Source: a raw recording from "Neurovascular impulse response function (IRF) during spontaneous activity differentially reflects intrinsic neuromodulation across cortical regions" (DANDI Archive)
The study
The authors image the dorsal cortex of awake, head-fixed mice during spontaneous activity with a wide-field microscope. They ask whether the relation between neuronal activity and blood vessels depends on neuromodulators (norepinephrine or acetylcholine) and arousal, and whether it differs across cortical regions.

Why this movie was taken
It is one recording of many, collected to measure neuronal, neuromodulator and blood signals together; it was not chosen for what it shows and may be uneventful. Female Thy1-jRGECO1a mouse, no stimulus. One hemisphere, front up, midline at left (possibly rotated or mirrored). Four simultaneous grey panels of the same field, brighter meaning more, left to right: neuronal calcium (jRGECO1a, -5.0 to +5.9% dF/F); acetylcholine (GRAB-ACh, -4.3 to +3.2% dF/F); total hemoglobin change (blood volume, -2.7 to +4.1 uM); deoxyhemoglobin change (-4.3 to +4.0 uM). Processed change-from-baseline excerpt, 0 to 37.2 s, 187 frames 0.2 s apart, each averaging two; lightly smoothed, masked black outside the brain. Motion and bleaching were not corrected for this movie. Single cells are not resolved; vessel outlines or dimming in panels 1-2 can be artefacts. No spatial scale. Pupil (run median 0.25) was 0.43-0.46 until about 4.5 s, then 0.16-0.33; whisking stayed at or below 0.10 of run maximum.

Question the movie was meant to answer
How do calcium, acetylcholine and hemoglobin signals vary over time and across the cortex during spontaneous activity, and how, if at all, are they related to each other and to arousal?

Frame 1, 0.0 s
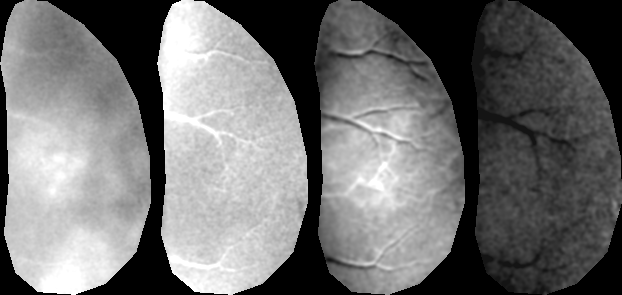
The dorsal cortex of this awake mouse couples three players: cortical neurons, whose calcium jRGECO1a reports; cholinergic axons, mainly from the basal forebrain, whose release GRAB-ACh senses; and the vessels that feed and drain the tissue. In other work, active neurons dilate arterioles within about a second or two, so blood volume rises and oxygenated inflow washes out deoxyhemoglobin. Acetylcholine rises with arousal and can alter both firing and vessel tone. The recording asks how these signals vary together without a stimulus.

The mouse starts in a relatively aroused state, its pupil well above the run median. Acetylcholine is high across the hemisphere, strongest at the anteromedial edge, whereas calcium is patchier: raised in medial-central and posterior cortex, lower anteriorly and laterally. Deoxyhemoglobin is below baseline nearly everywhere, most deeply in the trees that thicken toward the midline, probably veins carrying unusually well-oxygenated blood. Blood volume is highest in central-posterior cortex, including a small branching network with no matching deoxyhemoglobin loss, probably dilated arterioles. Oxygen supply therefore seems to exceed use, probably after activity that preceded this excerpt. The vein-shaped acetylcholine signal is likely residual hemoglobin absorption, and paired light-dark vessel edges in blood volume suggest slight brain movement.

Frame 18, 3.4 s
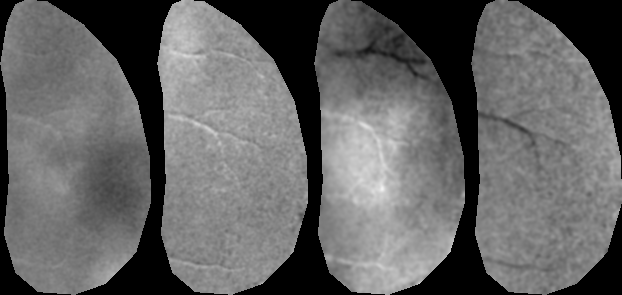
Medial-central neurons fired together three times and then fell quiet, while the wider hemisphere moved from oversupply back toward baseline. Calcium there surged at 0.6 s, again at 1.2 s and, more focally, at 2.0 s, dipping between bursts, and had almost gone by 2.8 s; posterolateral neurons then fell below baseline, probably as local excitation waned.

Blood volume nearly doubled hemisphere-wide in the single step to 0.6 s (about 1.2 to 2.1 uM) as the large veins turned from blood-poor to blood-rich. Venous refilling or slight brain movement explains that speed better than dilation by the first burst. Blood has since retreated to medial-central cortex, a persistence consistent with the repeated bursts sustaining local dilation, though this region began high. Anterior cortex and its vessel tree now hold less blood than baseline. Deoxyhemoglobin has recovered first in the tissue, while the large central vein remains low, as expected if it is still draining well-oxygenated blood.

Acetylcholine fell overall, lingering anteromedially, with no burst-shaped rise and although the pupil stayed large. Pupil size and this cholinergic signal therefore separate here, though rising deoxyhemoglobin absorption may exaggerate the fall.

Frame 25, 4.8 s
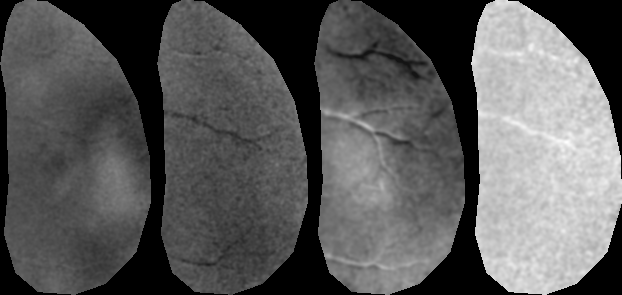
Inflow is now falling short of oxygen use, so the cortex swings from oversupply to extraction. Deoxyhemoglobin climbs above baseline across the hemisphere while medial-central blood volume declines, a pairing that suggests waning dilation rather than more blood. The central vein shows this regionally: its lateral tributary turns deoxygenated by 3.8 s, whereas the branch draining the still blood-rich medial-central cortex stays well oxygenated until about 4.0 s. The trunk then carries both, apparently side by side, probably as poorly mixed laminar streams.

Neuronal activity relocates. The posterolateral trough shifts forward and medially, and by 4.4 s neurons near the lateral edge become active; their patch spreads medially while most other cortex drops below baseline. Blood volume has not visibly answered there, but it is early for a vascular response.

Acetylcholine falls below baseline nearly everywhere, anteromedial cortex last. Its decline precedes the pupil constriction near 4.5 s, consistent with arousal ebbing, though hemoglobin absorption, seen in the darkened veins, probably deepens it.

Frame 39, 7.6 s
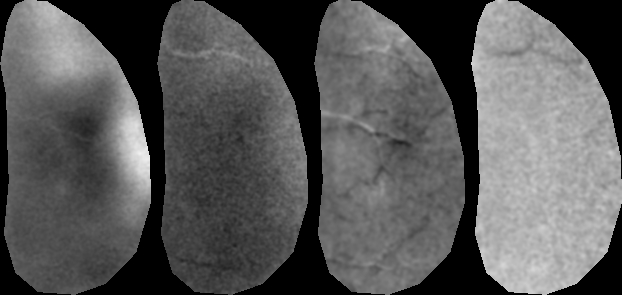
Under lower arousal, cortical activity becomes large and regionally segregated. Frontal neurons activate from 5.2 s, while the lateral patch gives way to firing that moves forward along the lateral rim to peak anterolaterally at 6.6 s. It weakens there, then surges farther back along the rim by 7.6 s, as frontal calcium rises again. Medial-central cortex stays suppressed behind sharp borders, suggesting distinct networks rather than one global wave.

Acetylcholine falls further, most in central cortex, with the pupil constricted. Because deoxyhemoglobin is easing and blood volume is not rising overall, absorption cannot readily explain this drop; it probably reflects reduced cholinergic release. In other work, low arousal favours slow, synchronized firing.

Frontal vessels refill above baseline by 7.2 s, and their vein turns better oxygenated by 7.6 s, plausibly following local activity, although refilling began too early to be wholly driven by it. Medial-central blood volume fades and a branch of the putative arterioles drops below baseline without matching deoxyhemoglobin change, consistent with constriction. The lateral rim shows no clear blood-volume response yet.

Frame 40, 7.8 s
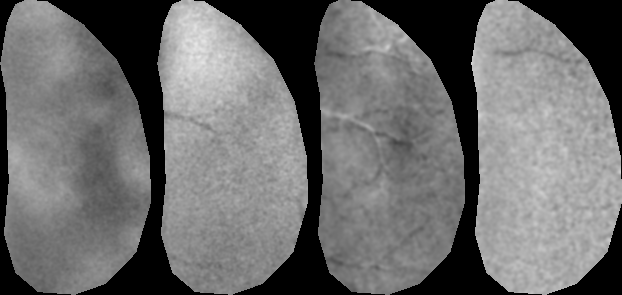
Acetylcholine abruptly rebounds across the hemisphere as the lateral calcium event collapses. GRAB-ACh rises by about 2.5% dF/F within one 0.2 s step, to around or above baseline, most strongly in frontomedial cortex. Blood volume barely changes and deoxyhemoglobin eases only slightly, so hemoglobin absorption cannot readily explain the jump. A phasic burst of cholinergic release is the likelier reading: the pupil remains constricted, but whisking is slightly raised in the 1.5 s interval that contains this moment, and in other work resting mice make whisker twitches shorter than 0.5 s, while cortical cholinergic axons track whisker movement (PMC10238096).

Neurons along the lateral rim lose most of their calcium signal, frontal calcium weakens, and medial-central and posterior cortex rises from deep suppression, in step with acetylcholine. The cholinergic rise may have disrupted the synchronized low-arousal pattern, but simultaneity does not show cause. jRGECO1a half-decays in about 0.4 s in mouse cortex (PMC4846379), so the rim must have shut off sharply, relaxing toward a silent level well below baseline; slight movement could add to the change. Vessels have had too little time to respond; the frontal vein remains relatively well oxygenated.

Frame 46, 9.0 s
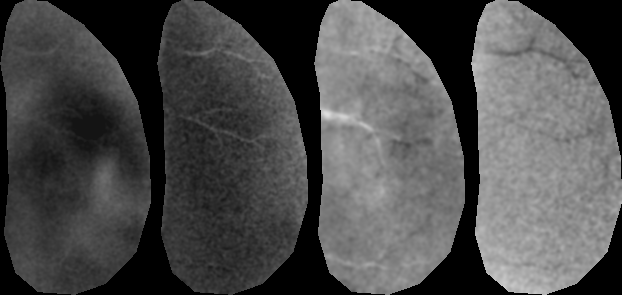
Cortical vessels refill while acetylcholine falls away, probably as the vascular part of the same brief event. Blood volume climbs from the moment of the acetylcholine jump and is above baseline across much of the hemisphere within 0.6 s. Deoxyhemoglobin briefly peaks at 8.0 s, notably in the central vein's trunk, then eases; by 9.0 s the frontal vein and the central vein's lateral tributary look better oxygenated than the tissue. Fresh inflow is probably starting to outpace extraction, though tissue deoxyhemoglobin remains slightly raised. The refill is too widespread and too tightly locked to the jump to be explained by lateral-rim firing alone; an arousal- or movement-linked response is a better candidate.

Acetylcholine fades over about 0.6 s, frontomedially last, then sinks well below baseline. This graded decay favours a brief release pulse over a single-frame glitch; rising blood absorption may deepen the later fall.

Neurons reignite posterolaterally at 8.0 s, then along the lateral rim and forward by 8.6 s, so the acetylcholine rise brought no lasting desynchronization. By 9.0 s an inner lateral patch remains active beside deeply suppressed central cortex, probably a local network's down state.

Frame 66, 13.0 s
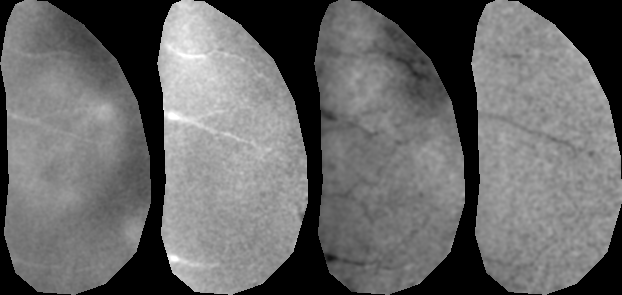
Cortical blood supply now follows neuronal activity regionally. Anterolateral neurons fall deeply silent by 9.6 s, and blood volume there drops further by 10.4 s, though it was already low. Lateral neurons fire in repeated bursts, near 10.0, 11.4 and most strongly 12.4 s, switching off between them. Local blood volume starts to climb about 0.6 s after the first of these and is highest near 12.4 s, when the central vein's lateral tributary turns better oxygenated. That is the first clear lateral match here, with a lag consistent with neurovascular coupling. The inflow advantage inferred at 9.0 s did not last: deoxyhemoglobin climbed hemisphere-wide by 10.4 s before easing.

From 12.8 s acetylcholine jumps in two steps, most frontomedially, as the lateral calcium event collapses and medial-central calcium recovers. This repeats the 7.8 s pairing, again with a constricted pupil but slightly raised whisking, suggesting recurrent brief arousals with cholinergic pulses. This time three large veins lose blood signal within 0.2 s and deoxyhemoglobin drops hemisphere-wide, too fast for arterioles. Reduced absorption therefore probably inflates GRAB-ACh, especially along veins. A twitch could account for both: in other work small movements raise intracranial pressure, which affects venous outflow (PMC8802326).

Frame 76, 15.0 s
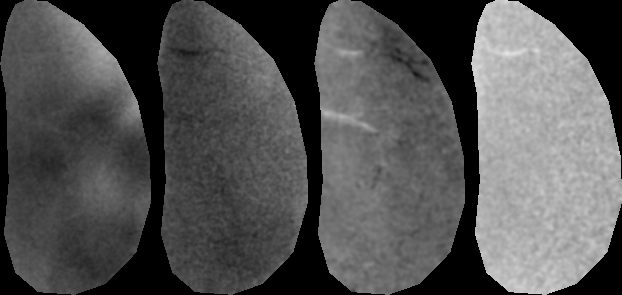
A sudden pressure change probably moved blood in and out of the large veins. The veins that had lost blood signal overfill by 13.2 s, mostly toward the midline, and largely relax by 13.6 s. That is too fast for neuronally driven dilation. Deoxyhemoglobin rises with blood volume in the frontal vein and near-midline central trunk, consistent with venous backup, perhaps from a breath or body movement; brain motion could contribute.

GRAB-ACh darkens along the same veins, confirming strong absorption there, and it falls across the tissue too while blood is high, recovering to around baseline at 13.6 s as the blood leaves. Hemoglobin therefore accounts for part of this dip and rebound. Yet at 13.6 s acetylcholine is raised frontomedially despite above-baseline blood volume, so some release remains likely. It then fades, ending lowest in the regions that had been highest.

As it fades, segregated firing returns: most neurons fall below baseline by 14.0 s while an anterolateral patch activates and spreads forward, joined by a posterolateral patch. Anterolateral vessels remain blood-poor. The lateral tributary stays well oxygenated until about 14.4 s, then deoxyhemoglobin rises hemisphere-wide by 15.0 s as blood volume wanes, so extraction again outpaces supply, and probably deepens the apparent acetylcholine fall.

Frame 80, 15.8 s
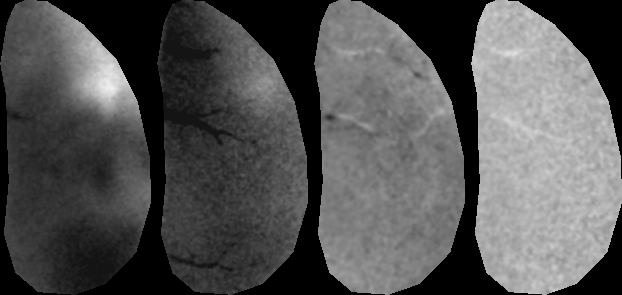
Anterolateral neurons reignite as vessels there begin to refill. Their calcium dips at 15.2 s, then surges at a sharp focus by 15.4 s and broadens. Lateral cortex behind it falls deeply silent before partly recovering, and posterior cortex is suppressed by 15.8 s, consistent with alternating local networks. The blood-poor anterolateral vessels recover from 15.2 s, too early for this surge but plausibly answering the activity begun near 14.0 s. A vessel reaching the lateral edge also fills without matching deoxyhemoglobin, so it is probably a dilating arteriole. Deoxyhemoglobin peaks around 15.4 s, marking the central vein, then eases as inflow improves.

Acetylcholine sinks overall, most frontomedially, but rises faintly over the firing focus. Local refilling should dim GRAB-ACh, so local release or jRGECO1a bleed-through is likelier than absorption. Meanwhile GRAB-ACh darkens along veins, even as their measured hemoglobin eases; a trunk spot also darkens in calcium and blood volume, so movement or failed hemoglobin estimation probably contributes.

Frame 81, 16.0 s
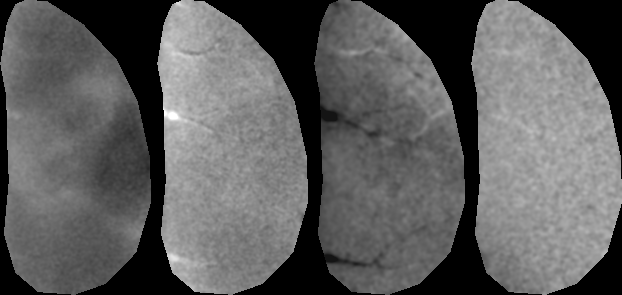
Blood abruptly leaves the large veins near the midline as acetylcholine rebounds, the third such jump after 7.8 and 12.8 s. Within 0.2 s, the central trunk and posterior vein lose blood signal and medial blood volume falls, while deoxyhemoglobin, already easing, falls further and its venous contrast fades. As before, this suggests a brief mechanical disturbance, perhaps a twitch or breath that alters pressure around the veins, rather than arteriolar constriction. Whisking is again slightly above its run median in this interval although the pupil stays small.

GRAB-ACh swings from deeply low to around or above baseline, most frontomedially, and is brightest over the emptied trunk. Reduced absorption therefore inflates it along veins, but the rise also spans tissue and resembles the 7.8 s jump that came without blood loss, so cholinergic release probably contributes.

The anterolateral calcium surge collapses simultaneously, lateral neurons read deeply low and medial-central and posterior calcium recovers. Local patches have shut off just as steeply without any jump, for example the lateral ones at 9.6 and 11.2 s, so the steepness is not itself evidence of a recording fault. A brief arousal that suppresses the local burst and lifts medial cortex fits, though cause is not shown.

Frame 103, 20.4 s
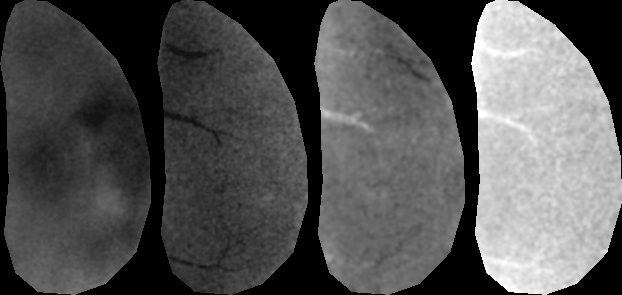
Blood supply answers local firing, a further brief acetylcholine pulse interrupts, and extraction then overtakes supply across the hemisphere. Medial-central neurons activate strongly by 16.4 s, and about 1 s after the anterolateral surge the vessels there are well filled and their vein is better oxygenated at 16.8 s. A central focus fires from about 17.0 s as surrounding blood volume rises, including a branching network without matching deoxyhemoglobin, probably dilated arterioles. This lag fits neurovascular coupling, and the filling is transient: anterolateral blood volume is low by 18.2 s.

Acetylcholine stays raised at 16.8 s after the trunk refills, so venous emptying alone does not explain the 16.0 s rebound. It sinks by 18.2 s, then jumps again at 18.6 s as the frontal, central and posterior veins empty within 0.2 s and deoxyhemoglobin drops: a fourth joint event, again with whisking above its median and a small pupil. The veins refill by 19.0 s.

Firing continues in shifting lateral and posterior patches while deoxyhemoglobin climbs to its highest level of this interval, strongest frontomedially and in the veins. Tissue blood volume stays near baseline, so insufficient oxygenated inflow is likelier than pooling. Acetylcholine sinks frontomedially by 20.4 s, probably deepened by absorption.

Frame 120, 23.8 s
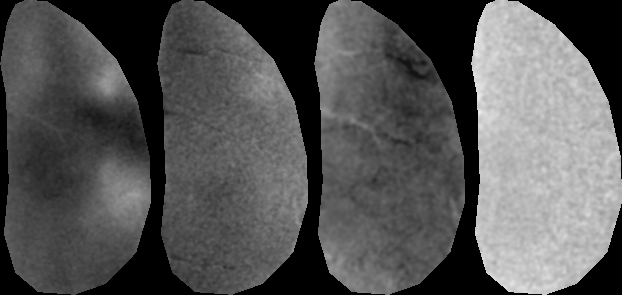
Lateral neurons fire strongly, and a brief arousal-like event and fresh blood then relieve the oxygen deficit. The neurons surge at 21.0 s beside silent medial-central cortex; by 21.6 s activity occupies frontal and anterolateral patches. The putative arteriole reaching the lateral edge is filling by 21.0 s and brighter at 21.6 s without matching deoxyhemoglobin, so earlier firing probably started its dilation.

At 21.8 s acetylcholine jumps by about 2.4%, most frontomedially, while medial-central neurons emerge from silence and the firing patches weaken: the fifth such event. Large veins lose some blood, yet the central trunk still darkens GRAB-ACh while surrounding tissue brightens, so venous emptying cannot explain it and real release is likely. Deoxyhemoglobin steps down with it and keeps falling hemisphere-wide until about 23.0 s, when the central vein's lateral tributary turns well oxygenated. The drop is too widespread for lateral firing alone; a vascular response to the brief arousal probably adds to the local inflow. Acetylcholine then fades.

Firing again alternates along the lateral rim, splitting by 23.8 s into anterolateral and posterolateral patches around a silent band. Blood volume wanes, lowest anterolaterally, and deoxyhemoglobin rises again: local firing has not yet restored supply.

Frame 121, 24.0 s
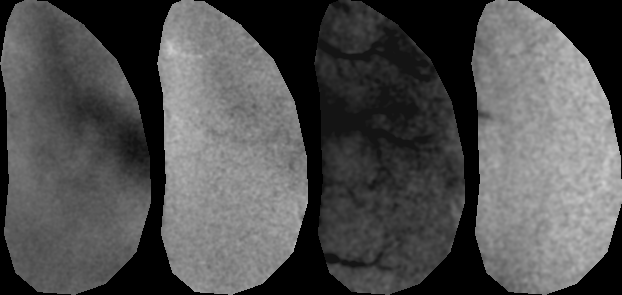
Blood leaves the cortex abruptly, and this is the largest emptying so far. Within 0.2 s the frontal, central and posterior veins lose blood signal together, and tissue blood volume falls below baseline across most of the hemisphere, most deeply in its anterior half. Deoxyhemoglobin drops too but stays above baseline, so much of the lost blood was probably deoxygenated. Arterioles cannot constrict that fast everywhere; a mechanical squeeze or pressure drop on the venous side, perhaps from a twitch or breath, fits better, and whisking is again raised in this interval.

Acetylcholine jumps from well below to around baseline, most frontomedially, for the sixth time. Lower absorption probably inflates it, as the dark vein lines largely vanish, yet GRAB-ACh also rises in posterior tissue where blood loss is milder, so some release is likely.

The anterolateral and posterolateral calcium patches collapse, while the silent lateral band persists. The persistence of that pattern argues against a long gap in the record, and the raised whisking favours a brief movement with arousal; slight brain motion may contribute to all four signals.

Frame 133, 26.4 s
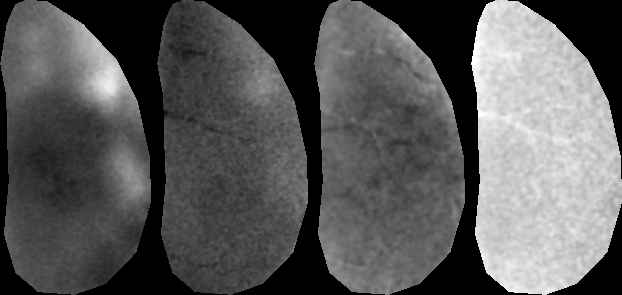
Cortical vessels refill within 0.4-0.8 s, too fast for arteriolar control and so supporting a brief mechanical disturbance. Refilling veins regain their deoxyhemoglobin contrast and again darken GRAB-ACh. The putative lateral arteriole then fills through 25.2 s without matching deoxyhemoglobin, probably a delayed answer to earlier lateral firing. Tissue deoxyhemoglobin dips as its oxygenated blood arrives, but the arteriole fades by 26.0 s, and deoxyhemoglobin then climbs hemisphere-wide while blood volume changes little: extraction overtakes supply again.

Acetylcholine drops between 24.8 and 25.2 s, while deoxyhemoglobin falls and blood volume stays steady, so waning release is likelier than absorption there; absorption probably deepens the later frontomedial low.

As it falls, firing becomes strongly segregated. Scattered lateral patches give way to an anterolateral surge, sharply focal by 26.0 s beside deeply silent central-lateral cortex, with a second lateral patch by 26.4 s. Vessels at the focus remain partly blood-poor. GRAB-ACh again rises faintly over it, as at 15.8 s, making bleed-through or local release likelier than chance.

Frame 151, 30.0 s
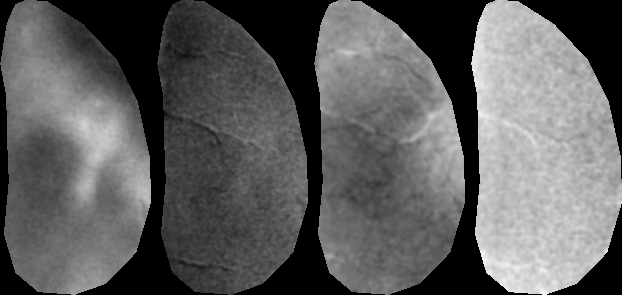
Lateral neurons fire strongly and their blood supply answers within about 1 s, clear regional neurovascular coupling. The anterolateral focus shuts off within 0.2 s at 26.8 s, with no jump in acetylcholine or deoxyhemoglobin, so a local network can fall silent steeply by itself. The lateral patch then surges at 27.0 s and spreads forward along the rim in repeated bursts while medial-central cortex stays suppressed. Lateral blood volume climbs from well below to above baseline between 27.2 and 27.8 s; by 28.2 s the central vein's lateral tributary loses its deoxygenated signal while its posterior branch keeps it. Deoxyhemoglobin eases hemisphere-wide by 28.8 s but stays above baseline. By 30.0 s the putative lateral arteriole fills strongly without matching deoxyhemoglobin, supporting its identity; continued firing, now a forked band, probably sustains its dilation. The central vein's filling at 28.2 s and emptying by 28.8 s is probably mechanical or slight motion.

Acetylcholine stays low, most frontomedially, with whisking at its lowest and no rebound, so bursts can end and relocate without one. The faint GRAB-ACh rise follows the firing focus from anterolateral to lateral cortex, favouring bleed-through, though local release remains possible.

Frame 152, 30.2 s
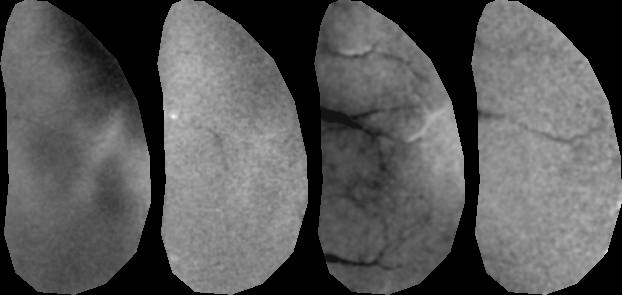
Veins empty abruptly while the dilated arteriole stays full, in the seventh joint jump of the signals. Within 0.2 s the central trunk and posterior vein lose blood signal and medial tissue blood volume falls, yet the putative lateral arteriole and lateral cortex remain blood-rich. Sparing of the arteriole fits mechanical emptying of the low-pressure veins, not constriction, and whisking, lowest just before, is clearly raised in this interval.

Venous emptying is not the whole story: deoxyhemoglobin falls from well above to near baseline even in lateral cortex that kept its blood. The lateral tributary turns better oxygenated, as expected after arteriolar inflow, but such hemisphere-wide reoxygenation in 0.2 s is implausibly fast for inflow alone, so movement-related optical error or a short recording gap may contribute.

GRAB-ACh jumps to around or above baseline, most medially and frontomedially. Reduced absorption contributes, and peaks as a bright spot on the emptied trunk, but the rise extends through tissue, so real release is likely. Lateral firing weakens without losing its forked outline, and anterolateral neurons stay silent, so any gap was short and gross movement is unlikely.

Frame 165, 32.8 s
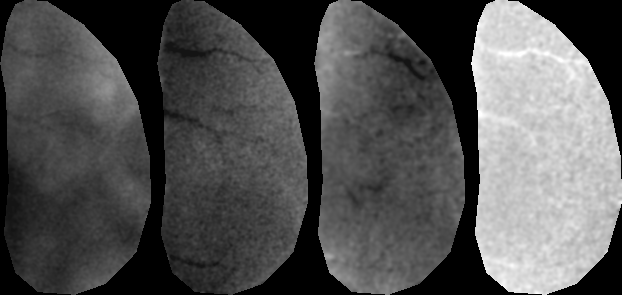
Inflow briefly oversupplies the cortex, then extraction overtakes it hemisphere-wide. By 31.0 s deoxyhemoglobin is below baseline across most of the hemisphere and lowest in the blood-rich lateral cortex and its tributary, as expected if a hemisphere-wide relief after the jump adds to a delayed response to the lateral firing. The putative arteriole then fades, lateral blood volume falls, and deoxyhemoglobin rises from frontomedial cortex to become strongly elevated everywhere by 32.8 s. Anterolateral vessels, whose neurons had been silent, become blood-poor; the frontal vein there turns deoxygenated despite low blood volume, favouring extraction over pooling.

Acetylcholine stays high frontomedially at 31.0 s although blood volume there has not fallen, favouring some real release. It drops by 31.6 s and ends lowest in the same region, probably deepened by absorption. As it falls, calcium passes from modest central-lateral activity near 31.0 s to segregated patches, with posteromedial cortex suppressed and anterolateral neurons active by 32.8 s.

GRAB-ACh stays bright along the refilled central vein at 31.6 s and darkens only as that vein deoxygenates, so its vein lines report oxygenation at least as much as vessel filling.

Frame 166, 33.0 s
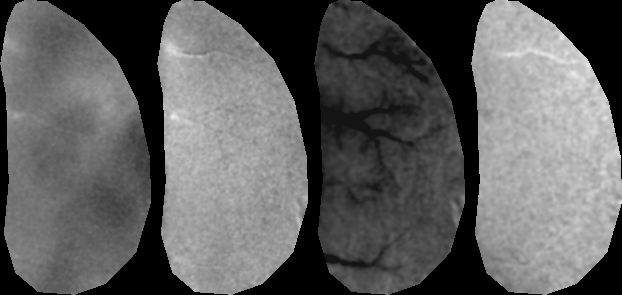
The cortex appears to lose blood from all its large veins at once, in the eighth joint jump. Within 0.2 s the frontal, central and posterior venous trees fall far below baseline and tissue blood volume drops hemisphere-wide, as at 24.0 s. Arterioles cannot act that fast. Simple venous drainage fits only partly: the frontal vein still shows raised deoxyhemoglobin, whereas the central vein loses that contrast. Some mis-estimated hemoglobin or slight movement (suggested by paired light-dark vessel edges) probably contributes.

GRAB-ACh rises by about 2.9% dF/F, from well below to around baseline even in posterior tissue, most strongly near the midline. Lower absorption inflates it, with a bright spot over the central trunk that appears faintly in calcium too, but release probably adds to it.

Anterolateral firing weakens but persists, posteromedial neurons recover toward baseline and posterolateral neurons fall silent. The intervals between jumps have been irregular, from about 2 to 6 s, and whisking is again above its median here; both fit spontaneous brief twitches or arousals better than a periodic technical fault.

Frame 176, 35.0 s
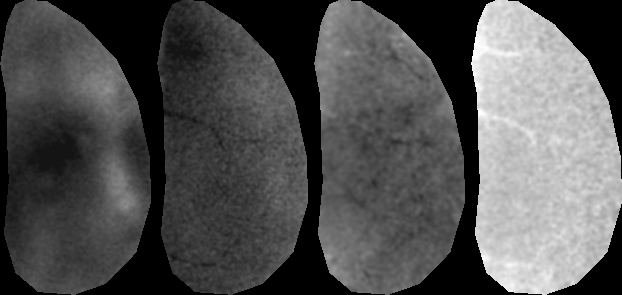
Fresh arterial blood briefly eases the oxygen deficit, but extraction soon regains the upper hand. The veins largely refill by 33.4 s, regaining their deoxyhemoglobin contrast, again too fast for arteriolar control. The putative lateral arteriole fills by 33.6 s with no matching deoxyhemoglobin, probably a delayed answer to earlier lateral or anterolateral firing. Deoxyhemoglobin then eases hemisphere-wide by 34.4 s, as expected if its oxygenated blood is arriving, but climbs again by 35.0 s as the arteriole fades and central-lateral blood volume wanes.

Firing becomes strongly segregated: scattered central-lateral and frontal bands give way to an anterolateral surge at 34.4 s, then to a lateral patch farther back, while medial-central neurons fall deeply silent. Blood has not yet answered this sequence.

Acetylcholine falls frontomedially between 33.6 and 34.4 s even as deoxyhemoglobin eases without rising blood volume, favouring waning release over absorption, which probably deepens the later low. GRAB-ACh again rises faintly over the anterolateral focus, consistent with bleed-through.

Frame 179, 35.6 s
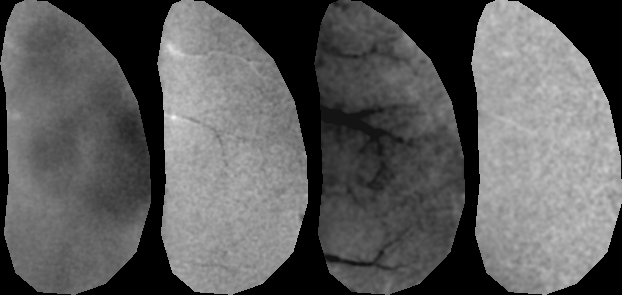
Cortical veins empty abruptly in the ninth joint jump, just after a lateral burst has ended. Lateral and anterolateral neurons fire harder at 35.2 s. By 35.4 s the lateral patch has already collapsed while activity persists frontally, with acetylcholine, blood volume and deoxyhemoglobin essentially unchanged, so a burst can end before the jump rather than because of it. By 35.6 s GRAB-ACh leaps, deoxyhemoglobin falls by about 1 uM, and the frontal, central and posterior venous trees and surrounding tissue lose blood signal, most around the central trunk, while lateral neurons read deeply low.

Acetylcholine ends around or above baseline, most medially; lower absorption inflates it, and paired light-dark edges along the frontal vein suggest slight movement, but some release is likely. Unlike the other jumps, this one falls in a 1.5 s interval whose average whisking is low, so a twitch is not documented here. Falling deoxyhemoglobin fits venous loss plus delayed oxygenated inflow, but any vascular response to the preceding firing is hidden.

